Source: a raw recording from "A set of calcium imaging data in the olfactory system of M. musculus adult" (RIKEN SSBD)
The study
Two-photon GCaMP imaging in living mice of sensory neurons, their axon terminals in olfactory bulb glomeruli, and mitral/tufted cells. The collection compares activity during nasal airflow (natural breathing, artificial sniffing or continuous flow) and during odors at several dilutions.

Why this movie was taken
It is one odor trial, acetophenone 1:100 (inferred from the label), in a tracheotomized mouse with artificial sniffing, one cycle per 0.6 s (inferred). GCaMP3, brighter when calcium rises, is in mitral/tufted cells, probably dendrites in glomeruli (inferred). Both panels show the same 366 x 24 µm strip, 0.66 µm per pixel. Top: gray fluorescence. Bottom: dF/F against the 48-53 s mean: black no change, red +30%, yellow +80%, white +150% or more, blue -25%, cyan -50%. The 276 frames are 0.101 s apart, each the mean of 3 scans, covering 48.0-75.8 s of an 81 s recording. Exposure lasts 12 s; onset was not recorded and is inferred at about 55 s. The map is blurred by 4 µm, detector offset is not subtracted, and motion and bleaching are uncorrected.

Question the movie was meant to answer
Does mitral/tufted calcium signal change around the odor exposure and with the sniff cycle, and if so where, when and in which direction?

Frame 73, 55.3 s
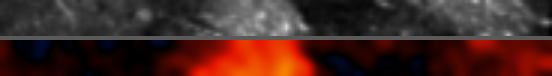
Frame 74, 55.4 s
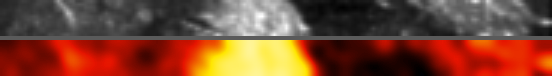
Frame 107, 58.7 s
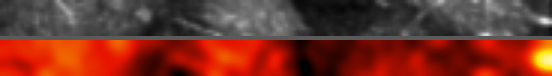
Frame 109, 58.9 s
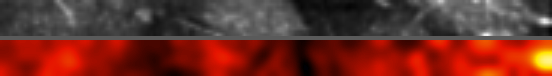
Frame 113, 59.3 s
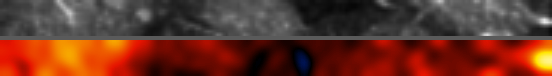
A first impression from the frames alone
One odor switches the same tuft from strong excitation to a low-calcium state that outlasts the odor. Frames: the tuft jumps at 55.3-55.4 s, passes the +150% map ceiling, crosses its mean at 59.5 s with odor inferred still present, levels off near -25%, and recovers only partly after 74.3 s. Its neighbours keep responding to every sniff throughout. Knowledge: GCaMP3 in tonically active cells can fall when input weakens or inhibition rises. Inference: the change of sign, the plateau and the late partial rise suggest a lasting change in this glomerulus, such as sensory adaptation, presynaptic inhibition or lateral inhibition, rather than simple decay to rest. Early bursts inside the reference period inflate the size of the drop, but the low state is deeper than the quiet intervals before odor.

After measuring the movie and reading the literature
Strong odor excites, then quiets, one glomerulus
In one smell-processing unit of a mouse's brain, the same odor caused a strong burst of activity and then, in all four trials, a calm state below its resting level that began while neighboring units were still responding and lasted about seven seconds after their responses ended.

Two tests are missing or failed, and they limit what follows. There is no odor-free, weaker-odor or sensory-terminal recording, so cause is untested. And a test for loss of the breathing rhythm, which I first claimed, came out against it.

What is seen concerns one glomerulus in four trials of one odor. Its mitral/tufted tuft is active at rest, with irregular calcium fluctuations. At about 55 s (inferred odor onset) it brightens about fourfold, enough to clip the display. By 57-59 s it is falling. At about 60 s it passes below every frame recorded before the odor in the excerpt, and in 4 of 4 trials all 128 frames from 60.5 to 73.4 s stay below the lowest of 69 pre-odor frames. In the main movie the plateau is 34% under the pre-odor median, and still 25-30% under the quietest quarter of pre-odor frames, so baseline bursts do not create it. A sustained rise begins at 73.5-74.8 s, and the active level is back before each trial. A stable bright spot, small tissue shift and absence of repeated frames argue against bleaching, drift and splicing. Averaging over 0.1 s and a single plane cannot make a 14 s drop.

The low state is also calmer: fluctuations shrink from 8.9-12.4% of the mean to 2.2-2.5%. Simple dimming of the indicator would leave that ratio unchanged, so it is unlikely to be the sole cause. Yet the resting fluctuations are not clearly tied to sniffs, and a small sniff-locked ripple persists in the low state, perhaps stray light.

The first reader's statement about neighbors needs narrowing. The right one follows sniffs until about 67.4 s, then dips itself; the left one adapts. When both stop, the centre does not rebound but sinks slightly and waits about 7 s. This argues against inhibition from these visible neighbors, not from unseen ones.

My preferred explanation, by inference, is lost excitatory drive after strong excitation, through sensory adaptation or terminal depression. Because the resting activity is not clearly airflow-driven, slow inhibition or afterhyperpolarization within the tuft's own circuit is a serious rival. Imaging sensory terminals or glutamate here would separate them.

The kind of event is known. The nearest paper opened, PMC8059884, reports biphasic glutamate responses and suppressed calcium with glutamate below baseline, for short odors. What is left as new is the duration and repeatability: a change of sign during one 12 s exposure and a low state outlasting the neighbors' responses. The likely source, Iwata and colleagues 2017 (cited), could not be read and may plot this trace.

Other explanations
1. Slow inhibition or afterhyperpolarization within the mitral/tufted cells or their own glomerular circuit (30%). For: local, follows strong activity, outlasts odor; the irregular resting bursts that vanish could be intrinsic. Against: nothing measured here excludes it.
2. Lateral inhibition from co-active neighbors (10%). For: neighbors active during the early plateau. Against: no rebound when both visible neighbors stop near 67.4 s. Unseen glomeruli remain possible, and the small fall then may be loss of stray light.
3. Acid shift or blood-related dimming of GCaMP3 as sole cause (5%). For: confined to the strongest responder; no reference dye. Against: simple dimming scales fluctuations with the mean, but SD/mean falls from 8.9-12.4% to 2.2-2.5% in 4 of 4 trials. A partial contribution is not excluded. The locked ripple alone does not exclude it (trial 7).
4. Burst-inflated baseline: rejected, 0 of 69 pre-odor frames reach the plateau range in any trial. Activity before 48 s is not in the file.
5. Bleaching, drift, focus, duplicates, display scaling: rejected by stable spot, 0.3 px shift, restored level before each trial, and the gray panel itself.
6. Plain indicator decay to rest: rejected; falls past rest and stays about 14 s against a 1 s decay.

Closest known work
PMC8059884 (opened, passages): nearest. Biphasic excitation plus suppression of glutamate in 3.5% of glomerulus-odor pairs; stronger adaptation at higher concentration; suppressed mitral/tufted calcium usually with glutamate below baseline. Differs: 2-4 s odors. Left as new: a 12 s exposure, with the change of sign about 4-5 s in and a low state of about 14 s that outlasts the neighbors' responses by 7 s, repeatable in one glomerulus.
PMC8474650 (opened, passages): output adapts more than input; 18/500 output measurements change from rise to suppression over repeated pulses. Differs: repeated pulses.
PMC4585128 (opened, passages): GCaMP2 habituation after 30 s odor, attributed to periphery. Differs: tests later odor responses, not resting level.
PMC5719977 (opened, passages): mean mitral response falls to about half by 15 s of odor. Differs: mean stays above baseline.
PMC13116878 (opened, passages): glomeruli have basal activity, so a fall below rest is possible. Differs: no such change of sign in passages read.
PMC7378796 (opened, passages): sniff-locked calcium in input and output. PMC5890244 (opened, passages): acetophenone activates the M72 glomerulus; only first sniffs analysed; our glomerulus is unidentified.

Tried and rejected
Came out against my reading: (a) loss of sniff locking in the centre. It is not established before odor, is absent as a loss in trial 7, and a small locked ripple persists in 4 of 4; the band-pass fall in a check mostly reflects irregular fluctuations, so the claim is dropped. Sub-blocks agree: locked-to-mean ratio below 0.7 in 9, 6, 2 and 8 of 10 blocks (trials 8, 6, 7, 10). (b) Peak against later depth across pixels: correlation about 0.1. (c) The centre falls slightly when neighbors stop, which could be stray light, so contamination of the plateau is possible.
Not claimed: altered sniff phase on recovery (four cycles and a step-like rise).
Not possible: odor-free, weaker-odor, sensory-terminal, glutamate, drug or reference-dye controls.
Projection, averaging, excerpting: single plane, three-scan means of 0.1 s; neither can create a 14 s drop, though averaging trims fast events. The 4 um blur affects only the map, not the gray measurements. The excerpt hides activity before 48 s and full recovery after 75.8 s. Searches on indicator pH and depolarization block were not decisive.

